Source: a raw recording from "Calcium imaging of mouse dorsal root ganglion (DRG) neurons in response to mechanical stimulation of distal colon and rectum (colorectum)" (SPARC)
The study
The authors remove mouse colorectum, spinal nerves and DRGs (T12 to S1) together, keep them in warm Krebs solution, stimulate the colorectum mechanically (distension, mucosal shear) and then chemically, and record which DRG neurons respond and where they lie.

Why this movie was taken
It is one of many recordings made to map colorectal afferents across ganglia; it was not chosen for what it shows and may be uneventful. It films a live T13 DRG of mouse 20200312 (female, 21.7 weeks, zymosan group) by widefield. VGLUT2 sensory neurons express GCaMP6f, brighter when calcium rises; few of a ganglion's neurons serve the colon. The stimulus, read from the file name, is fluid flow along the colorectal lining (mucosal shear); onset times are not recorded. Top: fluorescence, reduced in size. Bottom: same field, aligned, each spot's rise over its baseline relative to its surroundings (black none, white 4%), lightly smoothed; it hides field-wide changes, and focus shifts, movement, debris or dust can light it up. 175 frames, 0 to 34.8 s, one kept in 12, so brief events can be missed. Scale unknown; the record's pixel size and frame rate do not fit this file.

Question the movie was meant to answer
Do any cells in this ganglion change calcium during the recording with colorectal mucosal shear, and if so where and when?

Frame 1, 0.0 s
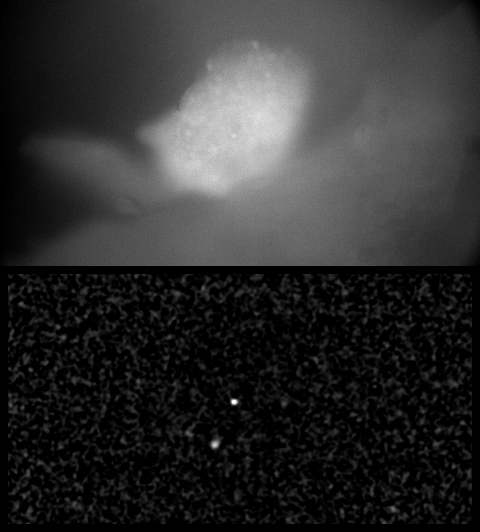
The T13 ganglion is a cluster of sensory cell bodies, each with one axon that splits, sending a branch to the periphery and another to the spinal cord. Here it is the bright oval mass, with a dimmer strand, probably its nerve or root, leaving one end. Its VGLUT2 neurons carry GCaMP6f, so resting calcium and scattered light from cells at many depths give the diffuse glow in which only some rounded somata stand out. When flow shears the colorectal lining, mechanically sensitive endings may fire; spikes reaching the soma open voltage-gated calcium channels, and GCaMP brightens quickly, then fades over a second or more as calcium is cleared. Few T13 neurons serve the colon, so any response should be sparse. Zymosan is used elsewhere to sensitise such afferents, but one recording cannot test that.

Most of the ganglion is at its baseline now, but two spots already stand above theirs: a compact one near the centre, matching a small bright point in the fluorescence, and a broader one near the margin closest to the underlying tissue. Both could be neurons with raised calcium, either spontaneously active or already driven, since shear onset is unknown. The central point is small enough that debris remains possible; a transient-like decay would favour a neuron.

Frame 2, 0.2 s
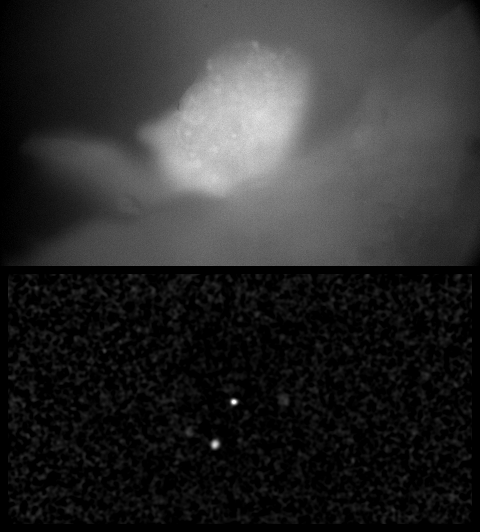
The same two spots stay above baseline, so the ganglion shows no clear new response over these 0.2 s. The marginal spot now looks rounder and slightly fuller, as a whole soma filled with calcium would, but the background grain has also dropped, so cleaner signal rather than more calcium could explain this. The central spot has kept its compact shape and is still at or near the top of the display range. Persistence argues against single-frame noise in both, but GCaMP6f in a soma usually takes longer than this to fade, so it cannot yet separate a neuron from a fixed particle.

Two much fainter patches, one beside the marginal spot and a broader one toward the opposite flank of the ganglion, recur where weak signal was already visible. They may be neurons with slightly raised calcium, perhaps deeper and blurred by scatter, but they are too close to the background to call responses, and nothing yet ties any of these spots to shear.

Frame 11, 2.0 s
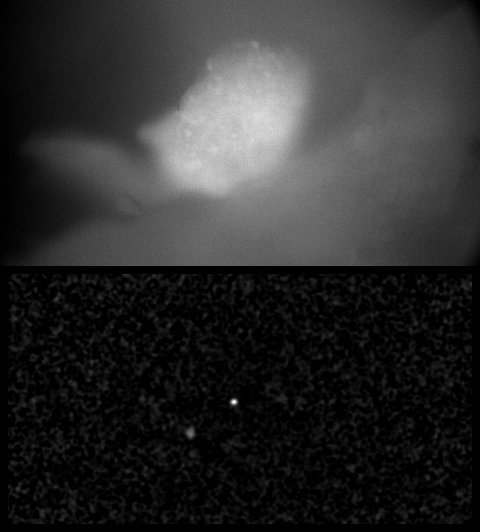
The neuron near the margin is clearing a calcium load: its signal falls steadily from 0.4 s and reaches background at about 2.0 s, without shifting position. A decay of a second or two suits a GCaMP6f soma after firing stops, as pumps and buffers lower calcium (somatic GCaMP6f in a similar preparation recovers in 1 to 2 s, PMC6513768), so this spot is now probably a neuron whose activity began before the recording.

The faint patch beside it has meanwhile brightened gradually from about 0.8 s, reaching about 1.5% by 2.0 s. One spike would usually raise GCaMP6f faster, so this neuron may be firing repeatedly at a low rate, with its transients summing, or lie deep and blurred. Opposite changes in near neighbours, with no measurable shift of the ganglion, argue against movement or focus as the cause.

The patch toward the opposite flank has weakened and is barely above background. The central spot has hardly decayed, which leans toward a particle or sustained calcium, but it sits near the display ceiling. Without shear onset, neither change can be called shear-evoked.

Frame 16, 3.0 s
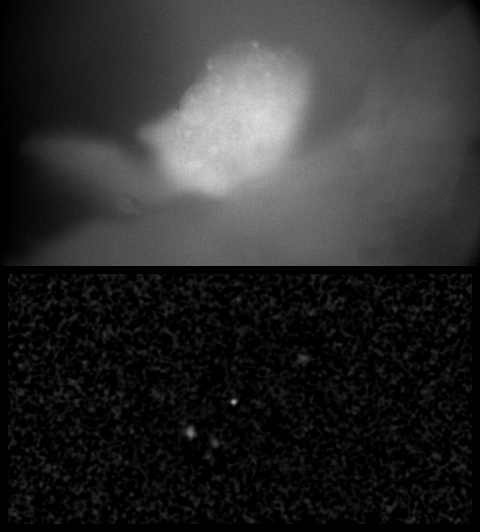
The marginal neuron that emptied by 2 s is loading calcium again. A soma-sized signal returns at the same place, close to the margin facing the underlying tissue, rising between about 2.6 and 3.0 s to roughly 1%, well below its first load. A rise over a few tenths of a second suits spikes opening calcium channels, and recurrence in one fixed place favours one neuron firing twice, but it needs to persist and then decay. A fainter patch beside it is barely above background. On the opposite edge of the ganglion, a weak, broad patch emerges from 2.6 s and is too faint to call.

The neuron that brightened earlier stays raised and gains a little, as repeated low-rate firing could explain. The central spot is fading, clearly below the display ceiling by 3.0 s. This weakens my earlier lean toward a particle: a neuron clearing calcium fits, though a particle drifting would also dim. Several sites changing so close together could share a drive such as shear, but its onset is unknown.

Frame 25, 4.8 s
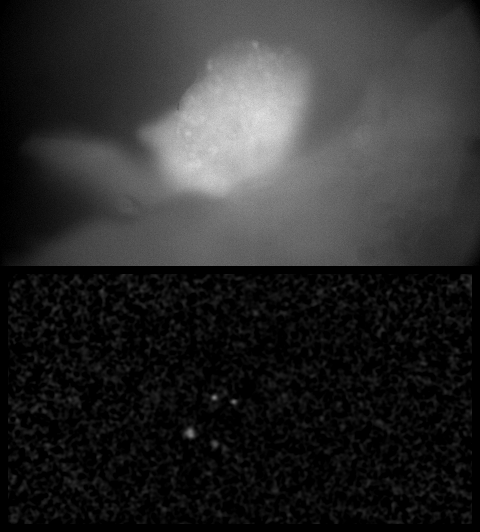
The neuron near the margin facing the underlying tissue appears to clear its calcium and fire again. The signal that returned at about 3.0 s fades through 3.6 s, is lost in background by 4.0 s, then comes back in place, faintly at 4.4 s and clearly at 4.8 s. Counting the load already present at the start, this is its third. Loss within about a second supports a GCaMP6f transient, and return to the same place suggests repeated bursts of one cell.

Its brighter neighbour stays raised throughout, probably through continued firing. A second compact spot, beside the central one, emerges mainly between 4.2 and 4.8 s; its rise could be calcium entry in another neuron, but needs to persist.

The first central spot keeps losing signal apart from a small rebound at 4.0 s, as a neuron clearing calcium with a few added spikes would; a particle is not yet excluded. The patch on the opposite edge is gone by 3.6 s, too weak and brief to count. Shear is still unproven as the drive.

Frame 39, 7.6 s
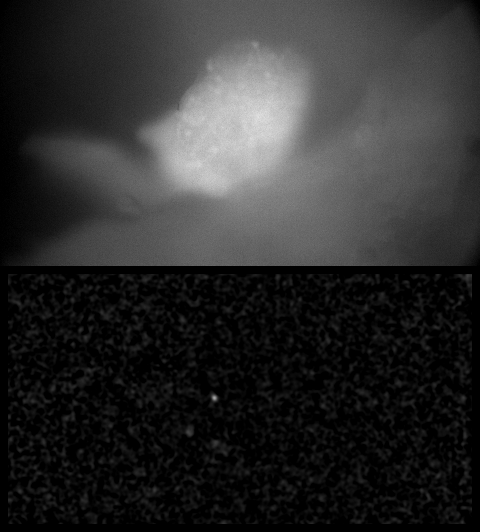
Calcium is passing between the two compact central sites while the marginal neurons run down. The second compact spot, which emerged near 4.5 s, climbs to a peak around 5.8 to 6.2 s, drops by 6.6 to 6.8 s and partly recovers by 7.2 s. The first central spot, raised since the start, keeps fading and is close to background by about 6 s. The two are separate, fixed sites with opposite courses, so one small neuron clearing calcium as another fires in bursts fits better than one particle moving.

The neuron that held raised calcium since about 2 s declines slowly from 5.2 s, then more sharply after 7.2 s, and is weak, though still above background, at 7.6 s. This is slower than the clearance in the first marginal neuron, so its firing is probably tapering off; slower calcium extrusion is another possibility.

The repeated burster near the margin loses part of its third load by about 5.2 s, holds a weak signal, and reaches background only at about 7 s. A faint patch beside it, at 5.6 to 6.2 s, may be an adjacent soma. There is no shared onset to suggest shear.

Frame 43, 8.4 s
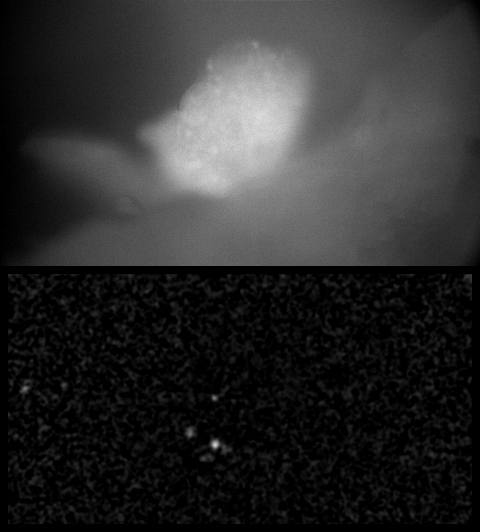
The repeated burster near the margin facing the underlying tissue is loading calcium for a fourth time, counting the load at the start. The weak signal present at 7.6 s condenses in place into a round, soma-sized spot, brightening steadily to become the strongest signal by 8.4 s, about 3% above baseline. A climb over about 0.8 s suggests calcium summing over several spikes rather than one. Its neighbour, whose firing I thought was tapering off, roughly doubles its signal by 8.4 s, so it has probably resumed some activity.

The second compact central spot dims at the same time, arguing against one shared brightness change. Weak patches also appear on either side of the burster, along the ganglion's lower edge; the ganglion does not shift measurably, so adjacent somata beginning to load, or light scattered from the burster, are likelier than movement. Spots beyond the ganglion, beside the dim strand's far edge, last only a frame or two and are probably drifting debris. Near-joint activation of two neurons would fit a common drive such as shear, but repeated spontaneous bursting fits too.

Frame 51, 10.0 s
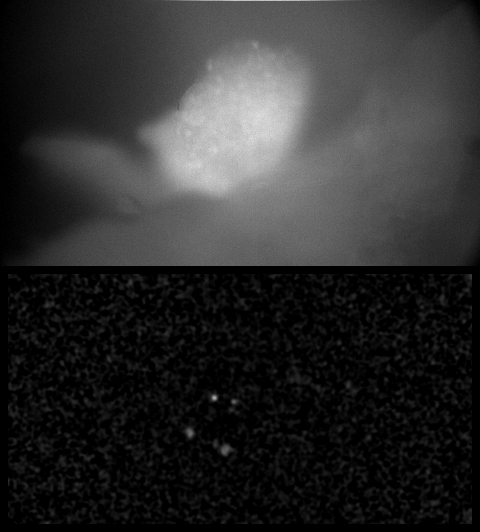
Calcium activity near the ganglion's margin is passing from one neuron to its immediate neighbour. The burster in its fourth load stays high to about 9.2 s, then falls to a faint remnant by 9.8 to 10.0 s. A decay within about a second in place again fits calcium clearance after firing stops. Beside it, one of the weak patches fills into a round, broader soma-sized spot by about 9.0 to 9.2 s and stays raised, so it is probably a second neuron. Both are visible together before the first fades, which argues against one cell shifting position. The patch on the burster's other side fades with it, as scattered light or a weakly active soma would.

The other marginal neuron stays raised, as continued firing would explain. The second compact central spot dips near 9.0 s and recovers by 10.0 s, while the first central site, quiet since about 6 s, reappears at 8.8 to 9.0 s in exactly its old place and persists. Return to one fixed place favours a small neuron over a drifting particle. The spots beyond the ganglion vanish by 9.0 s, so debris remains plausible there. Such staggered onsets do not point to a single shear onset.

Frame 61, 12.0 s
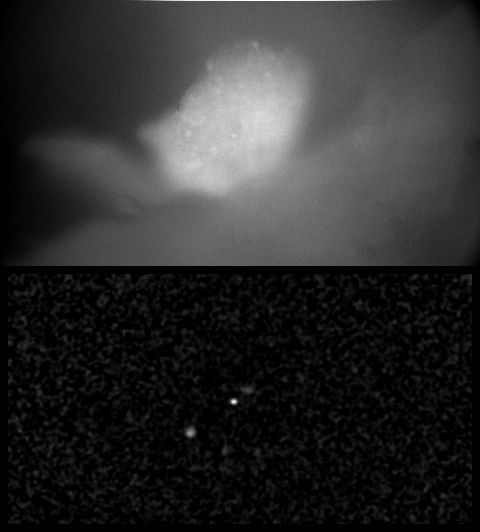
The burster close to the margin loads calcium for a fifth time. Its faint remnant brightens in place by 10.4 s, stays up at 10.6 s, weakens by 11.0 s and is lost by 11.4 s. Peaks near 0.3, 3, 4.7, 8.5 and 10.5 s suggest repeated, irregular bursts, each followed by at least partial clearance. The neighbour that filled at about 9 s instead declines slowly from 10.4 s to a faint patch at 12.0 s, so the two somata follow separate time courses. The other marginal neuron stays raised and brightens somewhat, as continued firing would explain.

The second compact central spot fades to background by 12.0 s, while the first, active since the start, climbs over about a second to the display ceiling and holds. Both are visible during the exchange and each keeps its own place, so two small neurons are now likelier than particles. From about 10.4 s a weak, elongated patch also appears beside the brighter one and strengthens to 12.0 s; it may be a deeper or out-of-focus cell or process. Onsets remain staggered, with no clear sign of shear.

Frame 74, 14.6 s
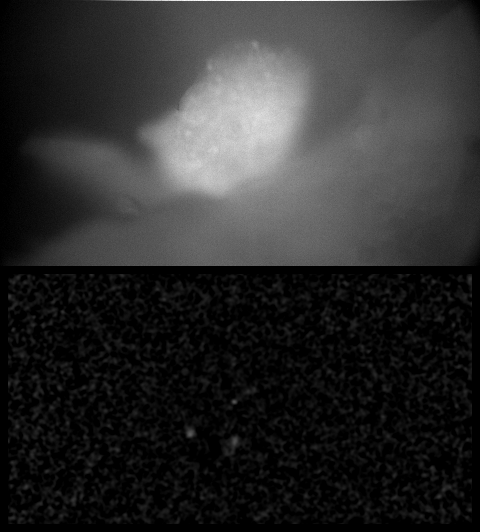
Calcium load is easing in the first compact central site while it builds in marginal somata. The compact spot stays near the display ceiling until about 13.2 s, then falls steadily to a weak remnant by 14.6 s, without moving, and the faint elongated patch beside it weakens too. A plateau followed by a decay of a second or more is what a small neuron would show when firing stops and calcium is cleared, and this is the second such decay at the same place.

The neuron that filled near 9 s loses its signal by about 12.5 s, then reloads weakly by 13.8 s. By 14.6 s the stronger signal lies just beside it, on the side away from the repeated burster, whose own place stays near background. A further neighbouring soma is therefore probably loading, rather than the burster. The sustained marginal neuron weakens from about 13 s but remains raised, so its firing has probably slowed.

A spot beyond the ganglion, visible only at 13.2 s, is probably drifting debris. Still no shared onset points to shear.

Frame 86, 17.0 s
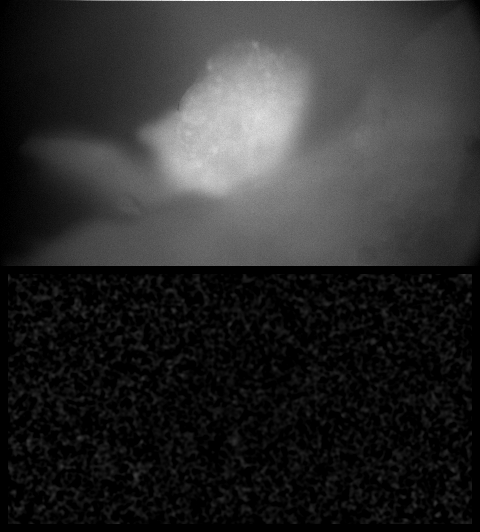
The ganglion is going quiet, though its active sites do not all stop together. The marginal neuron that had stayed raised for most of the recording falls steadily from 14.6 s to a faint remnant by about 15.8 to 16 s and is lost by about 17 s, as expected if its firing stopped and pumps cleared the remaining calcium. The compact central site loses its remnant by about 15.8 s, completing the decay begun near 13 s.

The soma that loaded near 14.6 s clears more slowly. It keeps about half its signal through 15.8 s, strengthens slightly at 16.6 to 16.8 s and is still weakly raised at 17.0 s, which a little further firing would explain, though at under 1% this second rise is close to noise. The repeated burster stays at background.

The near-joint decline could mean that a shared drive such as shear ended. However, the declines began at different times and one soma outlasted the others, so separate bursts running down remain as likely. The ganglion's position and sharpness do not change, so a focus shift is a poor explanation.

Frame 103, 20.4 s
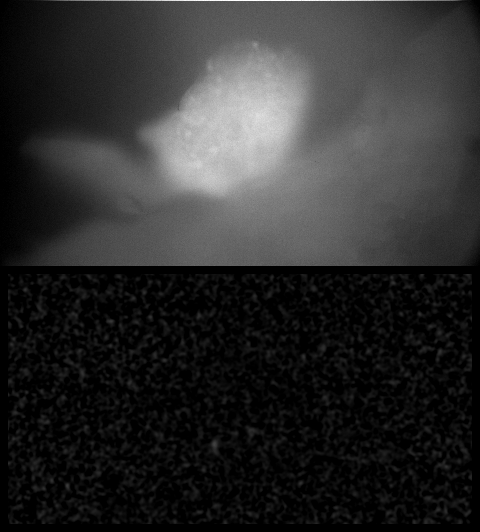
The ganglion stays quiet for most of this interval, and weak activity returns near the margin only at the end. From about 17.6 to 19.2 s no soma stands clearly above background, so the formerly active neurons are probably near resting calcium with little firing; at most a trace lingers until about 18.4 s at the soma that was active last. This is the longest spell so far with every site close to silent.

From about 20.0 s a small, somewhat elongated spot rises at the repeated burster's own place, reaching just under 1% by 20.4 s, with a weaker patch farther along toward the ganglion's interior. The same position and a rise over a few tenths of a second suit a small calcium load in that neuron, perhaps from a few spikes, and the tissue does not shift measurably. It is far weaker than the earlier bursts and must fill out or decay to be convincing. The lull does not show that shear stopped, nor this faint return that it restarted.

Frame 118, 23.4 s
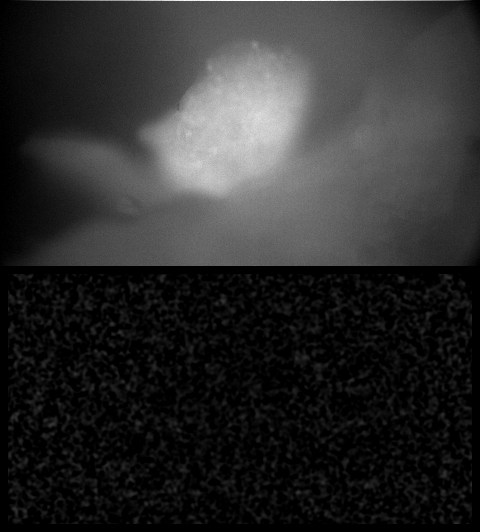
The ganglion's neurons fall quiet again, and the small load at the burster's place is not followed by a larger one. The signal drops from its peak at about 20.4 s to a trace at 20.8 s and background by about 21.2 s, and does not return by 23.4 s. The tail of the burster's fifth load cleared from a similar level in about 0.4 s, so this loss is not too quick for calcium clearance. A small transient from a few spikes is therefore plausible, while a shift of the soma's edge is unlikely because the tissue stays in place. At under 1% it remains tentative.

No other former burster, nor the central sites, rises clearly above background, so the near-silence that began around 17 s has lasted more than six seconds with only that small interruption. Spiking has probably stopped or become too sparse to raise somatic calcium detectably. Shear ending, afferents adapting to continued flow, or spontaneous bursts running down would all look like this.

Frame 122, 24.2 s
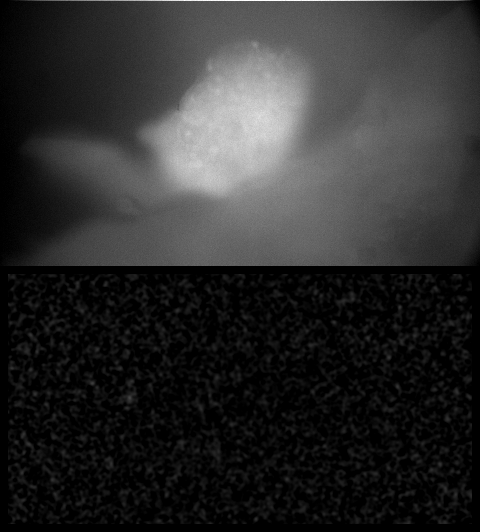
The ganglion is still essentially quiet, with only a doubtful hint of signal near the margin facing the underlying tissue, where the earlier bursters lie. A faint, narrow patch is just discernible on the marginal side of the repeated burster at 23.8 s and spreads, slightly broader, toward the burster's place at 24.2 s. A neuron firing a few spikes could produce so small a rise, but other parts of the ganglion show random fluctuations at least as large, so it cannot be told from noise.

A second weak patch, just off the ganglion's pointed corner near the dim strand, appears only at 24.2 s and is too brief to be read as a cell; noise or passing debris is likelier, since the ganglion stays in place. The central sites remain at baseline. Nothing yet counts as a new burst or a response to shear; the marginal patch would need to fill out into a soma and then decay.

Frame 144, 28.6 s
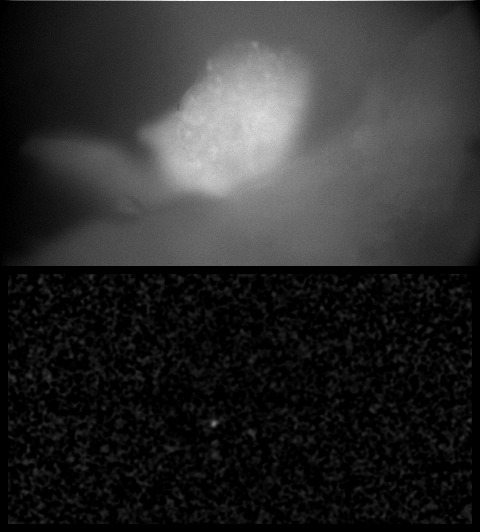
The long lull is ending at one compact site inside the ganglion, where a small neuron is probably loading calcium. The site is at background at 26.4 s, faintly visible at 27.2 s, clearer at 27.8 s and strongest at 28.6 s, about 1.5% above baseline. A rise over more than a second, in place, suits calcium summing over repeated spikes better than one spike. It lies between the two earlier compact sites and the margin, so it is a third site that had been silent until now. Its small size leaves a particle possible, and no decay has been seen yet to favour a neuron.

The narrow marginal patch from 24.2 s never fills into a soma. Weak, diffuse signal persists around the repeated burster's place from about 25.2 s, which allows sparse firing but no countable burst. A spot on the opposite edge at 25.0 s is gone by 25.6 s; it recurs where a fainter patch lay near 3 s, so a weakly active cell is possible, but so is debris. One site starting alone gives no evidence for shear.

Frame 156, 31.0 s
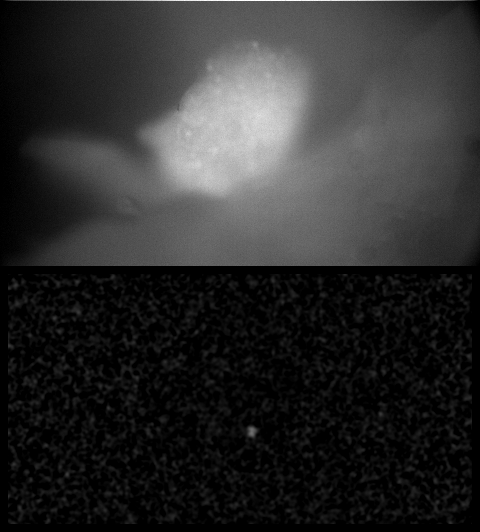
Calcium load is passing from one site in the ganglion to another. The compact central site holds its signal until about 29.4 s, then fades in place and is lost by 30.6 s. A plateau followed by clearance in about a second is the decay I was waiting for, so a small neuron that has stopped firing is now likelier than a particle, though loss of focus remains possible. A weaker patch near the margin, visible from 29.0 to 29.8 s, fades alongside it and may be another soma with sparse firing.

A different, broader soma-sized spot, in the half of the ganglion facing the underlying tissue, appears faintly at 30.2 s and strengthens to 31.0 s, as a neuron would if calcium summed over several spikes. It is faintly visible with the central spot at 30.2 s, so this is not one object moving. The opposite changes argue against general dimming, though not slight tilt. Staggered timing again gives no sign of a common shear onset.

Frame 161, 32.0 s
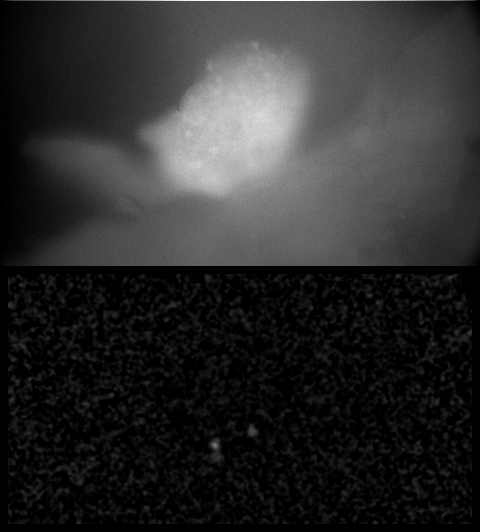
The repeated burster near the margin facing the underlying tissue fires again, giving its first strong signal since about 11 s. Its place is near background at 31.2 s, clearly raised at 31.4 s and stronger by 31.6 s, then holds to 32.0 s. The calcium rises by about 2% within 0.4 s, the sharpest onset of the recording, which suits closely spaced spikes opening calcium channels, faster than the gradual loading near 8 s. A fainter patch appears with it on the side toward the edge, in the place that was weakly raised between 29.0 and 29.8 s. Because that patch was lit then without a strong burster, a second soma is likelier than light scattered from the first.

The broader soma that loaded from 30.2 s stays raised in place, which supports sustained firing, and weakens by 32.0 s as calcium clearance begins to outpace entry. The two onsets are about a second apart, so a shared shear drive remains possible but unproven.

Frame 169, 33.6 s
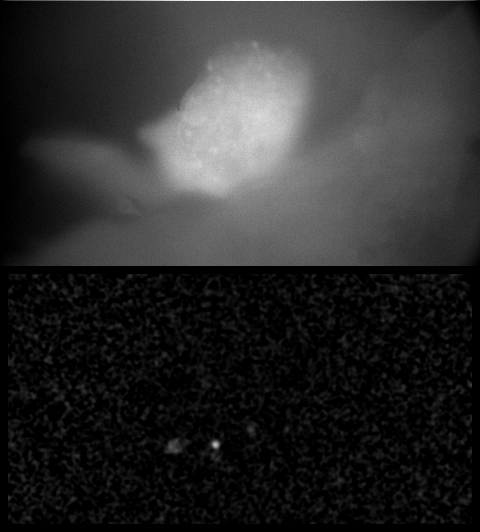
Calcium is rising at two sites near the ganglion's margin while the broader soma that loaded from 30.2 s clears most of its load. That soma weakens from 32.0 s to a faint signal by about 33.0 s, then gains slightly by 33.6 s, so a little further firing may be interrupting its clearance.

The burster that lit up at 31.4 s brightens further in place instead of decaying, reaching about 2.7%, so it is firing on rather than giving one brief burst. It keeps the soma-like width it had in its loads at the start and near 8.5 s, which supports the same neuron, while its companion toward the edge weakens after about 32.6 s.

Toward the dim strand, a broad patch emerges at about 32.8 s and strengthens to 33.6 s. Such gradual loading suits a larger or deeper neuron summing spikes; the tissue drifts too little to produce a rise this large, though its irregular outline leaves its identity open. Onsets remain staggered, so shear is still unproven.

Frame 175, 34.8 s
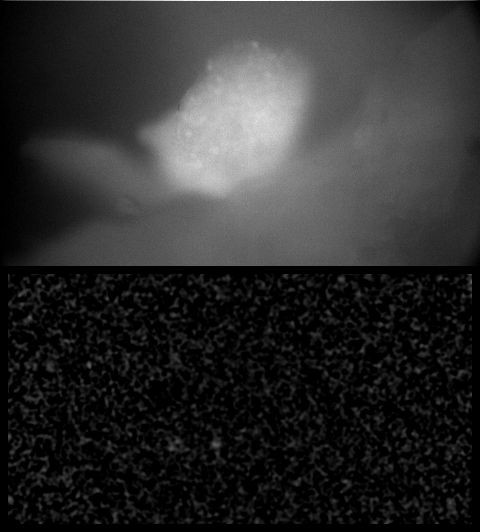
The last active sites are beginning to lose calcium as the recording ends. The broad patch toward the dim strand peaks near 33.8 s, falls by about a third by 34.2 s and then stays weakly raised. A larger or deeper neuron whose firing has slowed would look like this. The repeated burster holds to about 34.0 s, dims gradually to 34.6 s and is weak by 34.8 s. This in-place decay fits a neuron clearing calcium, but the noisier final frame makes the last drop unreliable, and its clearance is not seen to the end. The soma that loaded from 30.2 s keeps a small second rise until about 34.0 s and is near background by 34.4 s.

Over the whole recording, a few sites, mostly near the margin facing the underlying tissue, probably show neuronal calcium changes: repeated activity until about 17 s, a lull broken only by a small rise near 20.4 s, then renewal from about 27 s. One marginal neuron accounts for most of the bursts. The staggered timing and the unknown shear onset leave spontaneous bursting as likely as a colorectal response.

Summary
When flow shears the colorectal lining, mechanically sensitive endings can fire. Spikes reaching the soma let calcium in, GCaMP6f brightens, and it dims as calcium is cleared. In this T13 ganglion most of the field stayed near baseline, and a few fixed sites rose by about 1 to 4%. At 0 s a compact central and a marginal site were already raised. One marginal neuron loaded and cleared calcium repeatedly (peaks near 0.3, 3, 4.7, 8.5 and 10.5 s), and fired strongly again from 31.4 s. A neighbour held a long plateau until about 15 s, and other nearby somata had one or two slower loads. Two compact central sites alternated: the first was raised at 0 to 5 s and again at 9 to 15 s, the second at 4.5 to 11 s. From about 17 to 27 s the ganglion was nearly silent, apart from a small rise at the repeated burster near 20.4 s. A third compact site, a broader soma and the burster then became active, and activity was weakening at 34.8 s.

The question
Partly. A few sites probably change calcium, mostly in the half of the ganglion facing the underlying tissue. The best evidence is the burster's repeated rise and fall in one place, the neighbour's plateau that ended near 16 s, and the first compact site's return to exactly its old place. The ganglion hardly moved or changed sharpness, so movement and focus explain these poorly. The signal at 24.2 s does not count, and the one at 20.4 s is only tentative.

Whether shear caused any of this is not answered: onset is unknown, some sites were active at the start, and onsets were staggered. A recording of the same ganglion, probably during distension, shows the burster and the first compact site active at the same places. Their activity is therefore not specific to shear, though cells answering both stimuli exist (PMC6513768). No site rose by 3% within 0.2 s, the transient criterion used in that study, but one frame kept in 12 could hide this.

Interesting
1. One marginal neuron fired repeatedly, with peaks about 1.5 to 4 s apart, and again near the end. This could be spontaneous bursting, or firing driven by pulsatile flow or colonic contractions. I am fairly sure of the recurrence, unsure of the cause. Test: use every frame with a verified clock, log flow and colonic pressure, then stop flow or block spikes with tetrodotoxin, noting that some sensory neurons resist it. In inflamed paws, blocking the nerve with lidocaine silenced spontaneous firing seen in the ganglion (PMC11017743).

2. Near neighbours were active in overlapping sequence around 8.5 to 10 s. Colonic inflammation increases gap-junction coupling among satellite glia in mouse sensory ganglia (PMC4602093), so coupling is possible; chance or scattered light may suffice. My confidence is low. Test: confocal imaging, gap-junction blockers, and comparison with saline-treated mice.

3. Several sites fell nearly silent for about ten seconds, though they stopped at different times. Adaptation, a flow pause or independent bursts running down could do this; steady image sharpness makes a focus change unlikely. I am fairly sure of the lull, not of its cause. Test: repeated timed shear trials against no-flow controls.

